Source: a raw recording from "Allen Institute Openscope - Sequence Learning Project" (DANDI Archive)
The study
Head-fixed mice on a running wheel passively watch three 2 s greyscale natural movie clips (A, B, C) while two-photon imaging covers four visual cortical areas at two depths each. Random-order sessions come before and after training with the fixed sequence A-B-C. The study asks whether cortical neurons come to predict a learned sequence, and whether this is common to several areas.

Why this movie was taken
It is one of many recordings, an excerpt of a training session (repeats 133-143 of 500, 13 min in; one earlier training session on record). Awake male mouse 684475, 105 days old, Cux2-CreERT2;Camk2a-tTA;Ai93, has GCaMP6f in upper-layer excitatory neurons, brighter when a cell fires. Posteromedial visual cortex (PM), 276 µm deep. Left: fluorescence, fixed contrast. Right: dF/F against each pixel's median in this clip, 0% (black) to +58% (white), so steady brightness does not show; flickering speckle is noise. 142 frames, about 0.42 s apart, 0-59.26 s, each averaging 4 raw frames; motion-corrected, smoothed; 1.21 µm per pixel. The authors' cell segmentation failed here. Clips run back to back: A starts at -1.2 s, B at 0.8 s, C at 2.8 s, A again at 4.8 s, then every 6 s. Recorded running speed is 0 throughout.

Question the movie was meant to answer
Which cells, if any, change in fluorescence, when and where, and is there any relation to the clips or their order?

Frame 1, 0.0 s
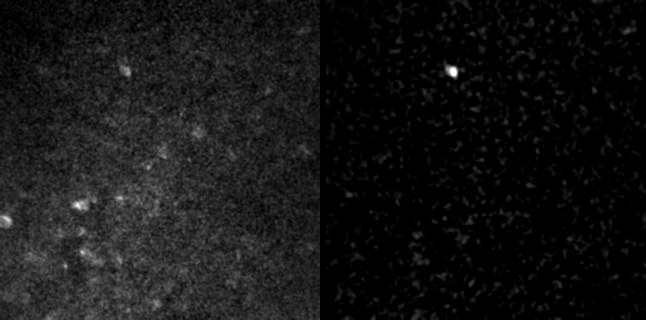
Excitatory neurons of the posteromedial visual area, a higher area that receives input from primary visual cortex, carry GCaMP6f here. When such a neuron fires, voltage-gated channels admit calcium, the sensor binds it and brightens within tens to hundreds of milliseconds, then fades over roughly a second as calcium is pumped out. With about 0.42 s per frame, single spikes blur together, so what can be read is bursts. At 276 µm the plane probably lies in deep layer 2/3 or near layer 4. The recording asks whether these cells follow particular clips, or come to anticipate the next one as A-B-C repeats.

At this moment the mouse is still and clip A has been on for 1.2 s. One neuron, in the upper part of the field, is well above its own median and reaches the top of the dF/F scale over a soma-sized spot, so it has probably just fired a burst; whether it is rising or decaying cannot be told yet. The brighter cells in the lower left are near their medians, so their glow reflects resting fluorescence, perhaps high sensor expression or chronically raised calcium, rather than a response now. The rest of the population shows no clear activity. One event during A does not establish tuning to A.

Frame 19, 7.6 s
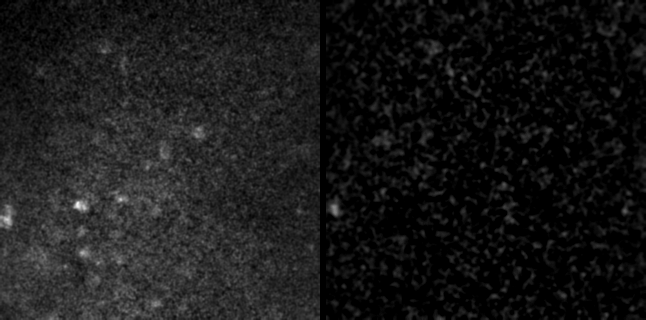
Three neurons fire overlapping bursts in the first A-B-C pass, then the sampled population goes nearly quiet. The upper neuron's calcium falls to about a third of its level as B starts and jumps back 0.5 s into B. Clearance cannot reverse, so it fired a second burst; it is near baseline by late B. A second neuron, right of centre, turns on late in A, dims at the clip change, strengthens again 0.5 s into B and has faded 0.8 s later. Its first burst therefore preceded B. The brightest lower-left neuron starts to rise at that same 0.5 s, exceeds the scale from 1.3 s into B and is back near its median by mid-C. Its steady glow therefore belongs to a cell that can still fire strongly. The shared rise could reflect one scene early in B, a brief change of state, or chance.

On the next pass the upper neuron shows only a modest rise midway through A, and the right-of-centre neuron is at baseline 0.8 s into B, so responses look sparse and probably unreliable, as is common in awake cortex. The lower-left neuron's late-B test is still to come. A cell at the left edge, touching a steadily bright one, brightens 0.9 s into the first B and again 0.8 s into this one. The bright cell keeps its place and level, so this is probably its neighbour firing rather than residual motion, at nearly the same point in the clip both times.

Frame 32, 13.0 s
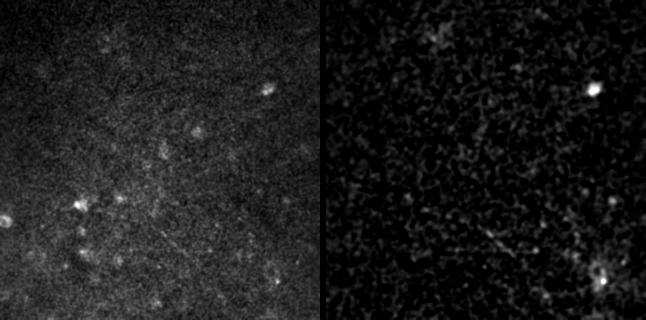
Firing passes among a few different neurons rather than recruiting the population together. The brightest lower-left neuron stays near its median late in B, so its strong late-B event did not repeat. A neuron just below and beside it rises early in C, is stronger 0.5 s later, has faded by early A and rises weakly again midway through A. At the upper-right corner, a weak rise in C is followed by a strong transient already present 0.1 s into A, still high at 0.5 s and gone by late A. So early a peak leaves little time for visual drive by A, but each sample averages over about 0.4 s, so whether firing began before or after the change cannot be told. A bottom-edge neuron flashes once, midway through A.

Another neuron, at the right below that corner, is already raised late in A and exceeds the scale 0.2 s into B. Its rise therefore began before B, but one event cannot separate a response to A, anticipation of B and spontaneous firing.

A ring-like soma at the lower right now brightens with a thin process and several puncta. GCaMP is usually excluded from the nucleus, hence the ring; calcium has probably spread through dendrites or axons after a burst. Whether they belong to that cell is unclear, and a small focal shift could also reveal them.

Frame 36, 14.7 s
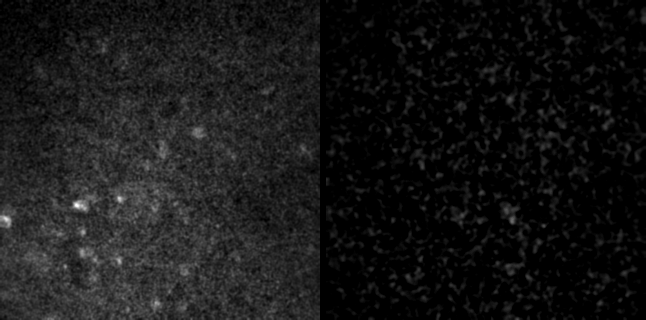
The population falls quiet again as B runs to its end, with the earlier bursts decaying and no strong new one replacing them. The right-hand neuron loses most of its signal within about 0.4 s of its peak near B's onset, keeps a weak glow for roughly another second, and is at baseline by late B. Its main burst had therefore probably ended soon after B began; the tail may be slow calcium clearance or a few later spikes.

The lower-right soma also fades within about 0.8 s, while the thin process and puncta go sooner. Thin neurites often clear calcium quickly, so this fits a real transient, but a brief focal shift is not excluded.

The left-edge neighbour brightens weakly 0.6 s into B, by under 20% of its median. This is its third rise in three Bs, each 0.6-0.9 s after onset, which makes it the first cell here with repeatable timing. A soma-sized patch near the lower centre brightens weakly early in B and lingers faintly to its end, probably a modestly active or slightly out-of-focus neuron. The brightest lower-left neuron stays near its median for a second repeat of late B, weakening the case that B drives it reliably.

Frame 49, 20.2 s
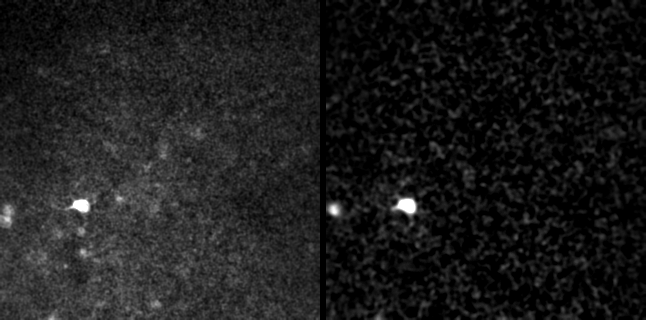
The brightest lower-left neuron fires strongly again late in B, its second such event in four passes. That partly reverses the earlier weakening of the case for B, although two of four could still be chance. Its soma exceeds the scale 1.4 s into B, having been near its median 0.4 s earlier, and a short stub, probably a proximal dendrite, brightens with it.

The left-edge neighbour fires its strongest burst so far, rising 0.5 s into B, peaking at 1.0 s and still high at 1.4 s. It has now risen in all four Bs at nearly the same point, so a scene early in B is a plausible drive. A cell at the bottom edge peaks 0.5 s into B and has largely faded. At that same moment a thin winding process, well over 100 µm long, lights up across the centre and is gone one sample later, as expected of a calcium transient in a neurite whose soma lies out of plane.

Earlier, just as C replaced the previous B, the right-of-centre neuron burst strongly 0.3 s into C and faded over the next 0.4 s, while the lower-centre patch rose weakly beside it. The sampled frames of A then held only weak signals.

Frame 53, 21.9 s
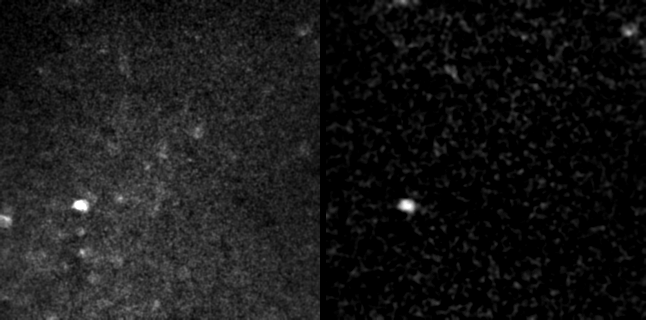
The brightest lower-left neuron fires at least two bursts across the change from B to C. Its soma stays above the scale to 1.8 s into B, falls to a weaker signal 0.2 s into C, exceeds the scale again 0.4 s later, and is fading by mid-C. Decaying calcium cannot rebound like that, so the second rise probably reflects new spikes. Early C may therefore matter to this cell too, but it was near its median by mid-C after its first late-B event, so firing spontaneously in clusters is an equally good explanation.

The left-edge neighbour has decayed nearly to baseline by 0.6 s into C. At that moment the small upper neuron, the one active at the start, flashes, and it has nearly faded one sample later. Having fired before in A and B, it now fires in C, so no single clip explains it. The upper-right corner neuron is raised 1.1 s into C; it also rose in C before its earlier peak in A, so the coming A offers a test.

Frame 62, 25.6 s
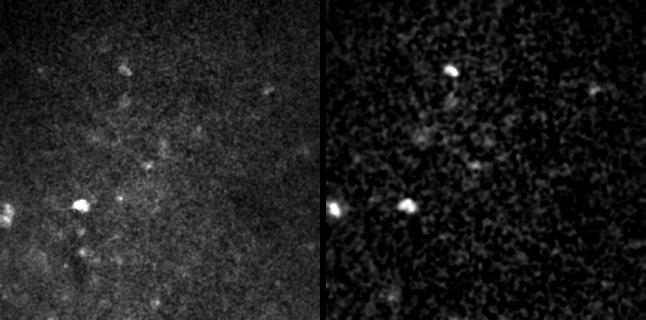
The brightest lower-left neuron fires its largest burst of this stretch late in A, which weakens the idea that it favours B. It stays weakly raised through the C-to-A change, is climbing 0.7 s into A, is far above the scale by 1.6 s, and is still well raised at 0.8 s into B. Clustered, partly spontaneous firing now fits better.

The upper-right corner neuron fails its test, with no rise in the sampled frames of A. Below that corner, the right-hand neuron that spanned A to B two passes ago turns on 1.2 s into A, stays bright 0.4 s into B and then fades. The recurrence deserves watching, but anticipation is not shown. A neuron below the brightest cell also fires briefly late in A.

In B, the small upper neuron that flashed early in C fires again. The left-edge neighbour fires abruptly 0.8 s into B. It has now risen in every one of five Bs, always within about 0.6-1.0 s of onset and never in A, which makes it by far the better B candidate. Faint central patches may be neuropil activity or weakly active cells.

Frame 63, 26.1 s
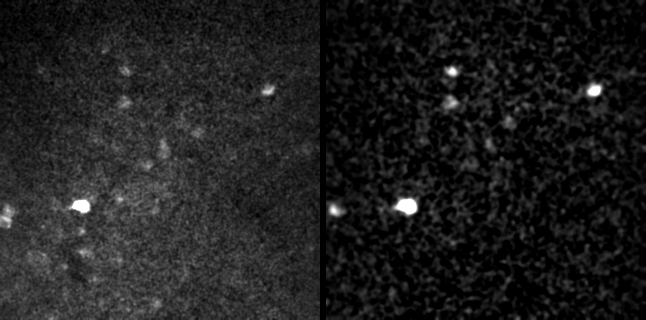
The right-hand neuron below the upper-right corner fires again midway through B: its fading signal rebounds past the top of the scale between 0.8 and 1.3 s into the clip. Calcium clearance alone cannot reverse, so this probably reflects a fresh burst, and the cell's activity is not confined to the A-to-B change. That makes a pure anticipation of B less convincing, though one response to each clip remains possible.

The brightest lower-left neuron also strengthens and fills its whole soma, so it probably added spikes to the calcium left from its late-A burst. Its high level in B is therefore not an independent B response.

Meanwhile the left-edge neighbour loses about a fifth of its signal in one sample and the small upper soma only begins to dim, as when a brief burst has just ended. A soma just below the latter keeps brightening. The faint central patches change places rather than rising together, so scattered weak activity is likelier than a common change.

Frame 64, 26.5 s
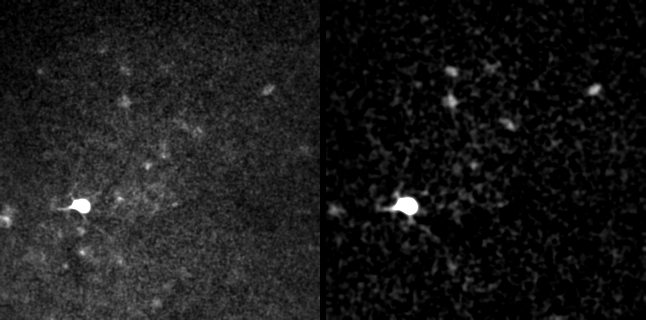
The brightest lower-left neuron is firing harder still, 1.7 s into B, and calcium now reaches its dendrites: a process to one side lights up for several tens of micrometres, with shorter stubs above and below the soma. Spikes travelling back into dendrites open calcium channels there, so a strong burst probably explains this, though a slight focal shift may help expose the processes. The soma is past the top of the scale, so its own rise cannot be measured. The cell has now been strongly active late in B on three of five passes. This time the activity began late in A, so a prolonged burst remains as plausible as a B response.

The right-hand neuron, the small upper soma and the left-edge neighbour all fade, each as if its burst had ended. The soma below the upper one stays raised. One central patch keeps its place and sharpens into a short curved shape, so it is probably a real active cell or neurite, although most others remain near noise.

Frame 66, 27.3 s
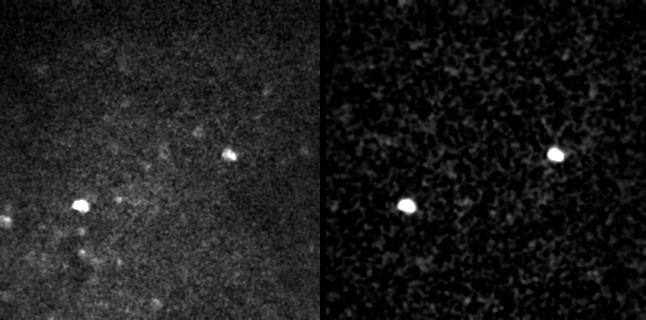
A neuron right of centre starts a strong burst as B gives way to C. It is weakly above baseline about 0.1 s into C and past the top of the scale 0.4 s later, a fast rise that fits several closely spaced spikes. The same cell burst 0.3 s into C two passes ago, so it has now fired early in C on two of five passes. It failed on the other three and first fired across the A-to-B change, so a C response is only a possibility. The first weak rise comes so near the clip change, and each sample averages over so long, that a response to C's onset, late-B drive, anticipation and spontaneous firing cannot be told apart. A rise at the next B-to-C change would make a stimulus link more likely.

The brightest lower-left neuron keeps a saturated soma into C while its dendritic signal disappears within one sample. Thin dendrites clear calcium faster than the soma, so its burst is probably easing. The soma below the upper one and the curved central patch fade in that same sample. Steady cells and puncta elsewhere keep their brightness, so several bursts ending together explain this better than a focal shift. The upper-right neuron decays to baseline.

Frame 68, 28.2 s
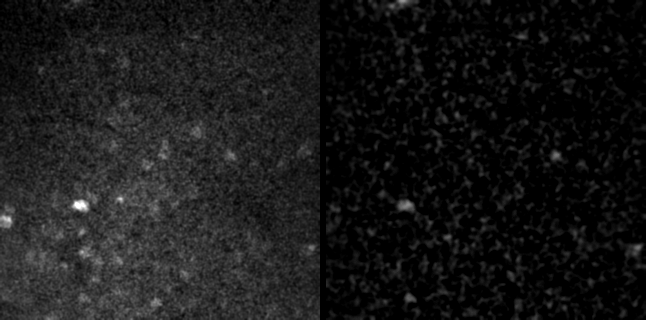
The two strongly active neurons are falling silent as C plays on, and their calcium is being cleared. The right-of-centre neuron and the brightest lower-left neuron remain near or above the top of the scale 0.9 s into C, then drop to weak signals by 1.4 s. That fast loss fits GCaMP6f decay after firing has stopped or greatly slowed. The right-of-centre cell's brief transient looks like one burst, whereas the lower-left cell has been raised in sampled frames from A through B into C. Such prolonged activity is hard to tie to one clip, and it strengthens the case for clustered firing driven partly by internal state.

The lower-left soma keeps its resting glow, so a large focal shift is unlikely to explain its decline. Weak rises appear at the top, bottom and right edges just before A returns. They could be a few neurons starting to fire, but residual motion at the margins is also possible, so they do not show anticipation of A.

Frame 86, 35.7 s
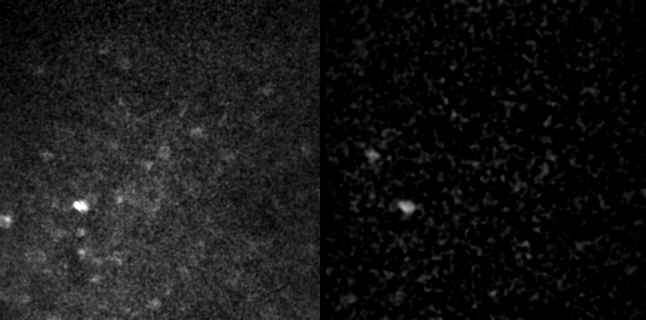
Most of the population falls nearly silent for this pass, but the brightest lower-left neuron fires one more burst late in A. It is weakly raised early in A, jumps close to the top of the scale 1.5 s into the clip, and drops to a weak signal one sample later. It is at its median by mid-B and remains there early in C. The right-of-centre neuron is also at baseline then, whereas it had passed the top of the scale at about that point one pass earlier, which weakens a C-onset response. The left-edge neighbour shows at most a faint rise 0.7 s into B, its weakest so far.

Isolated cells still fire: a small soma below and beside the brightest neuron flashes 0.6 s into A and again as that neuron bursts, and an upper soma rises modestly late in C. Thin processes at the lower right brighten faintly for one sample as B ends.

In the next A the brightest neuron fires moderately 0.5 s into the clip and is already dimmer at 0.9 s, while an upper-left soma flashes with it and a different, weaker soma above it follows. It has now been active in three successive As, but peaking at 1.6, 1.5 and 0.5 s, so it is not locked to one scene.

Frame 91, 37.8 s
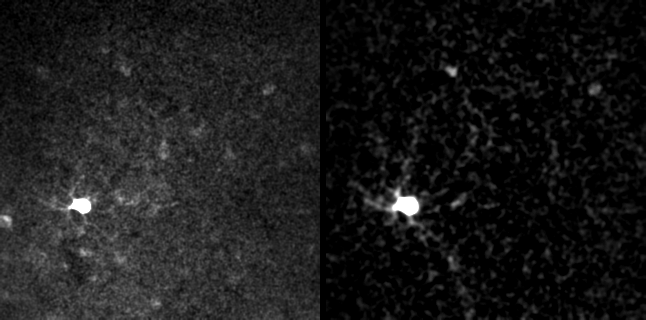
The brightest lower-left neuron fires its most far-reaching burst so far, and it does so in B. Its moderate A event has two peaks, at 0.5 and 1.3 s, and decays to a weak signal by 0.2 s into B. The soma then jumps past the top of the scale by 0.6 s, so new spikes must have been added. By 1.0 s several dendrites light up around it, probably through back-propagating spikes. This renews the case for B, but its varied timing still fits clustered firing.

The right-hand neuron that spanned A to B twice before turns on 1.3 s into A and fades gradually through B. Such recurrence, in three of seven passes, suggests late-A drive or anticipation of B, and spontaneous firing remains possible. The small upper neuron fires 0.6 s into B, just after the right-of-centre cell flashes weakly at 0.2 s; that cell's earlier bursts came in C, so its timing now differs. The left-edge neighbour stays at baseline throughout, its first outright failure in seven Bs. That shows its B activity is not obligatory rather than that it lacks a preference.

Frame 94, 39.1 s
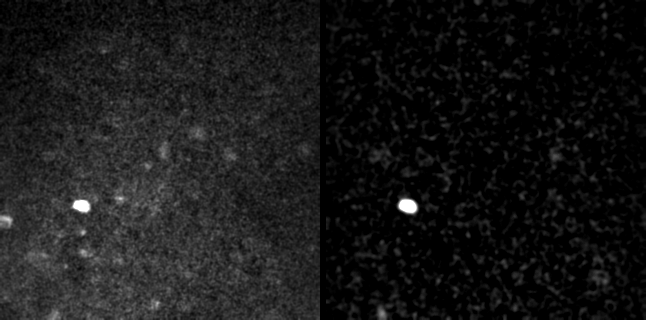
The brightest lower-left neuron's burst is easing as B gives way to C. Its dendrites lose most of their signal by 1.4 s into B, leaving short stubs beside the soma, and by 0.3 s into C only a compact soma remains past the top of the scale. This outside-in loss fits quick calcium clearance from thin processes and slower clearance from the cell body. Small steady puncta near the soma hold their level throughout, so a focal shift is not needed to explain the dendrites appearing and fading.

The cell has now been strongly active late in B on four of seven passes, a possible bias rather than a reliable response; its early-C signal may be partly carry-over.

The small upper soma and the right-hand neuron fade within one sample. A cell near the centre rises modestly 1.4 s into B and is gone by 1.9 s, and a weak spot appears at the bottom edge early in C. The rest of the population shows no clear response to C's onset.

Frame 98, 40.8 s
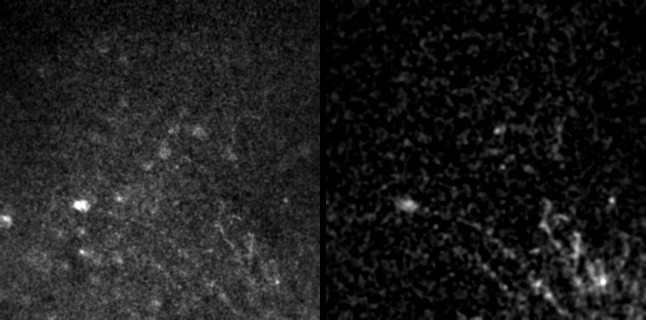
Thin neurites across the lower right light up together as C gives way to A. Within one sample, winding processes and puncta appear there, along with a fine line running from near the brightest neuron toward that corner. The ring-like lower-right soma and some of the same puncta that lit early in the third B light again, and a spot near the centre, over 150 µm away, joins them. Steady cells and puncta across the rest of the plane keep their brightness. Calcium entering the dendrites of the lower-right neuron, and axons or dendrites of other cells, is therefore the likelier reading; a local or very small focal shift is not excluded. The sample falls so close to A's start that a visual response to A is doubtful, and anticipation is not shown.

The brightest neuron stays near the top of the scale until 1.1 s into C, drops by 1.5 s and is slightly higher again as A begins. So long a plateau suggests that it kept firing into C. A neuron near the centre right, a neighbour of the cell that burst early in C before, rises modestly 0.7 s into C and fades by 1.5 s.

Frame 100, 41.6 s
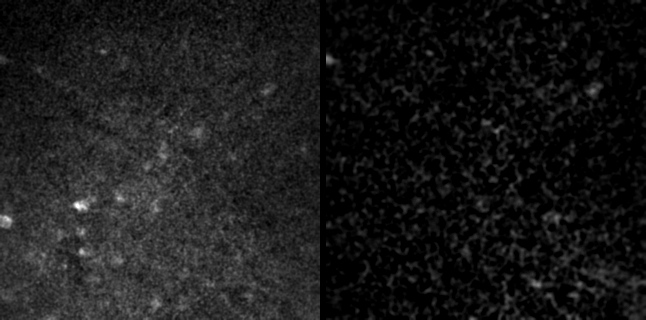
The lit neurites at the lower right go dark early in A, over about 0.8 s, as calcium transients do. By 0.4 s into A the corner haze and the ring-like soma have lost much of their signal, yet one process now shows as a more continuous line of several tens of micrometres. By 0.8 s almost all of it is gone. Different neurites fading at different rates fits several processes that were active together and are clearing calcium, or the last one firing slightly later. Steady cells and puncta elsewhere keep their brightness as the neurites fade, so displacement of the whole plane is less likely, although a small local movement could add to the change in that one line.

The brightest neuron was still moderately raised at A's onset and is at its median by 0.4 s, so its long B-to-C burst is over and A does not restart it in these samples. The neuron below the upper-right corner, seen spanning A to B before, rises weakly 0.8 s into A, as does a spot at the upper left edge, where motion is a concern. Late A will show whether the former strengthens.

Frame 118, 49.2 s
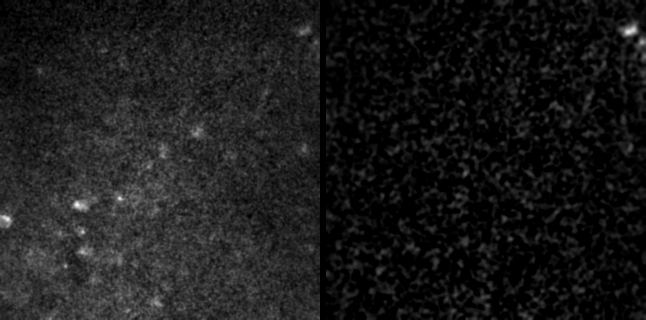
The population returns to sparse firing, and the candidate clip preferences mostly fail. The neuron below the upper-right corner, weakly raised in A, is at baseline 0.1 s into B and shows no somatic rise 0.4 s into the next B, weakening anticipation. The left-edge neighbour stays silent through this B, its second failure running.

The brightest lower-left neuron is near its median for most of B and rises modestly, by about a quarter, in a single sample 1.8 s into it, then is silent in C. At that moment two of the lower-right processes light up again along the same paths, one about 100 µm long, with the same central spot, and are almost gone one sample later. This time the ring-like soma stays dark, so these neurites probably belong at least partly to another cell. Repetition along fixed paths fits recurring activity, though recurring displacement would look similar.

The upper-right corner neuron is modestly raised 1.3 s into B, silent by early C, then bursts strongly 0.4 s into the next B. Because it earlier fired in C and A, no single clip explains it. A neuron near the centre right goes from baseline late in C to the top of the scale 1.1 s into A, and is cleared by early B, as after one brief burst; its right-of-centre neighbour rises weakly as that A ends.

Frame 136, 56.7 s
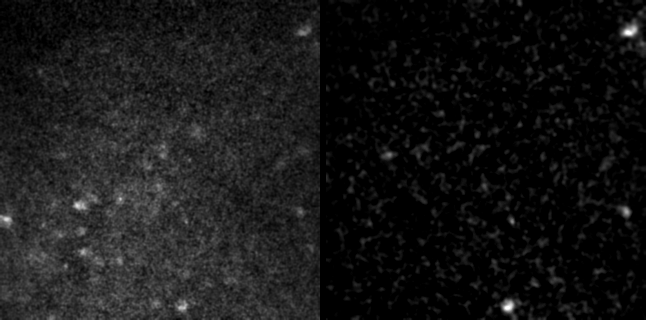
The left-edge neighbour fires again, strongly, 0.8 s into B after two silent Bs, at the same point in the clip as its earlier bursts. It rises weakly once in mid-C, its only clear onset outside B so far, and stays at baseline in the next B. It has therefore fired about 0.5-1.0 s after B's onset in six of ten passes, with a seventh too faint to be sure, and never in A. No other cell here repeats its timing so well, and a scene early in B is the simplest explanation.

Elsewhere firing stays sparse, then two neurons are active as B ends. The upper-right corner neuron is silent by 1.6 s into the first B, still silent 0.7 s into the next, on by 1.1 s and at the top of the scale to 1.9 s. It has now been raised in three successive Bs, which revives a possible B bias, but its onset shifts by up to 0.9 s and it fired earlier in A and C, so locking to one scene is unlikely. A right-edge neuron lower down peaks by 0.7 s into B and is fading as a bottom-edge neuron bursts; the latter flashed once before, in A, so spontaneous firing explains them equally well.

The brightest lower-left neuron has no clear rise late in either B, further weakening its B preference. The neuron below the upper-right corner is silent late in A and early in B, which again argues against anticipation. An elongated upper-left signal late in A is brief, probably neurite activity.

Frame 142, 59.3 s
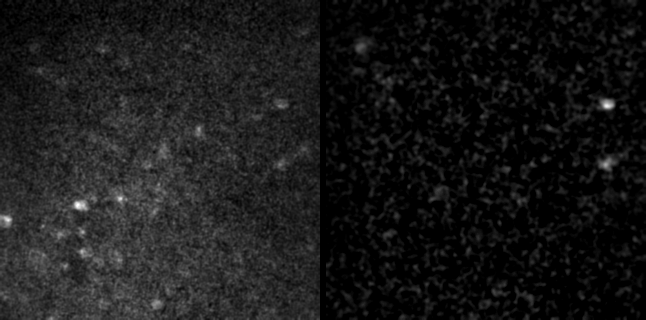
Activity passes to a new set of neurons during C, while the cells active late in B fall silent. A left-of-centre neuron, faintly raised at the end of B, exceeds the scale 0.4 s into C, weakens, then rebounds by 1.6 s, so it probably fired a second burst. A neuron beside the bottom-edge cell flashes in a single sample early in C. The bottom-edge neuron peaks at that moment; it and the upper-right corner neuron have faded by 1.2 s.

Two right-hand neurons then diverge. The lower rises weakly early in C, peaks at about 0.8-1.2 s and decays slowly into A. The upper turns on by 0.8 s, dims, then strengthens 0.5 s into A, probably with added spikes. Its rise began before A, so A's onset did not start it, and one pass cannot show anticipation.

The clip ends with sparse, shifting firing. Across these ten passes one cell stands out: the left-edge neuron, whose rises cluster early in B, is a credible though unconfirmed B responder. The others are too unreliable to establish clip tuning, and no cell shows sequence prediction.

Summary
Calcium enters a PM excitatory neuron when it spikes; GCaMP6f brightens and fades within about a second, so this movie reports bursts and probably misses many single spikes, as in other recordings from this mouse line [PMC8060029]. Firing was sparse and moved among a few cells, never recruiting the sampled population together.

The brightest lower-left neuron dominated: it fired late in the first B, from about 20.2 to 21.9 s, from A through B into C (about 23.5-28 s), at 30.3 s, and from about 35.3 to 40.8 s. Its rebounds imply added spikes, and signal reached its dendrites at 26.5 and 37.8 s. It then showed only one weak rise, at 44.6 s.

A smaller left-edge neuron fired more regularly, early in B on most passes. Other cells fired irregularly: an upper neuron in all three clips, a right-of-centre neuron (0.4-1.3, 15.1 and 27.3 s), a right-hand neuron from A into B on three passes, an upper-right corner neuron in three successive Bs (about 44-57 s), and two right-hand neurons at 57-59 s. Thin processes at the lower right lit up at 40.8 s and again at 44.6 s.

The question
Partly. Individual neurons clearly change, and one change is related to a clip. The left-edge neuron rose 0.5-1.0 s after B's onset in six of ten passes (peaks at 1.7, 7.6, 13.4, 19.8, 25.6 and 49.6 s), perhaps faintly in a seventh, never in A and only once clearly in mid-C. Such alignment is unlikely by chance (p about 0.0002 when each pass is shifted at random in time, with 24 sites examined). What is probably the same cell, in a training session two days later, also rose only in B, 0.6-1.3 s after onset, in four passes, mostly weakly. A scene early in B probably drives it, but because B always followed A, drive by B cannot be separated from an effect of the order.

The rest shows no reliable relation. The lower-left neuron was strongly active late in B on four of ten passes, yet it also fired in A and C. The right-of-centre neuron burst early in C on two passes only. Cells that rose before a clip change did not do so consistently, so anticipation is not shown. Random-order sessions and all 500 repeats are needed.

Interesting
1. The left-edge neuron repeats its timing in B but varies from a faint rise to over 50%, and is silent in some passes. Gain may vary with arousal or attention while the drive stays fixed. I am fairly confident of the timing; the cause of the variation is a guess. Test by averaging this cell over all repeats and over B when it follows other clips in random order, with pupil size as a covariate.

2. The lower-left neuron alternates between clustered bursting, often outlasting a clip, and about 18 s with only one weak rise. Its dendrites light up in the strongest bursts and dim before the soma, as expected of back-propagating spikes with faster clearance in thin processes. Internal state may gate the bursting. Confidence is high for the clustering, moderate for the dendritic explanation. Test with pupil and facial movement, and faster multi-plane imaging.

3. Processes across the lower right appear together at 40.8 s, with a ring-like soma that also lit at 13.0 s, and some of the same paths relight at 44.6 s without that soma. Steady cells elsewhere keep their brightness each time, so recurring calcium in the neurites of at least two cells is likelier than brain movement, though a small or local focal shift is not excluded. Test with a calcium-independent structural marker, which would change with displacement but not with calcium.

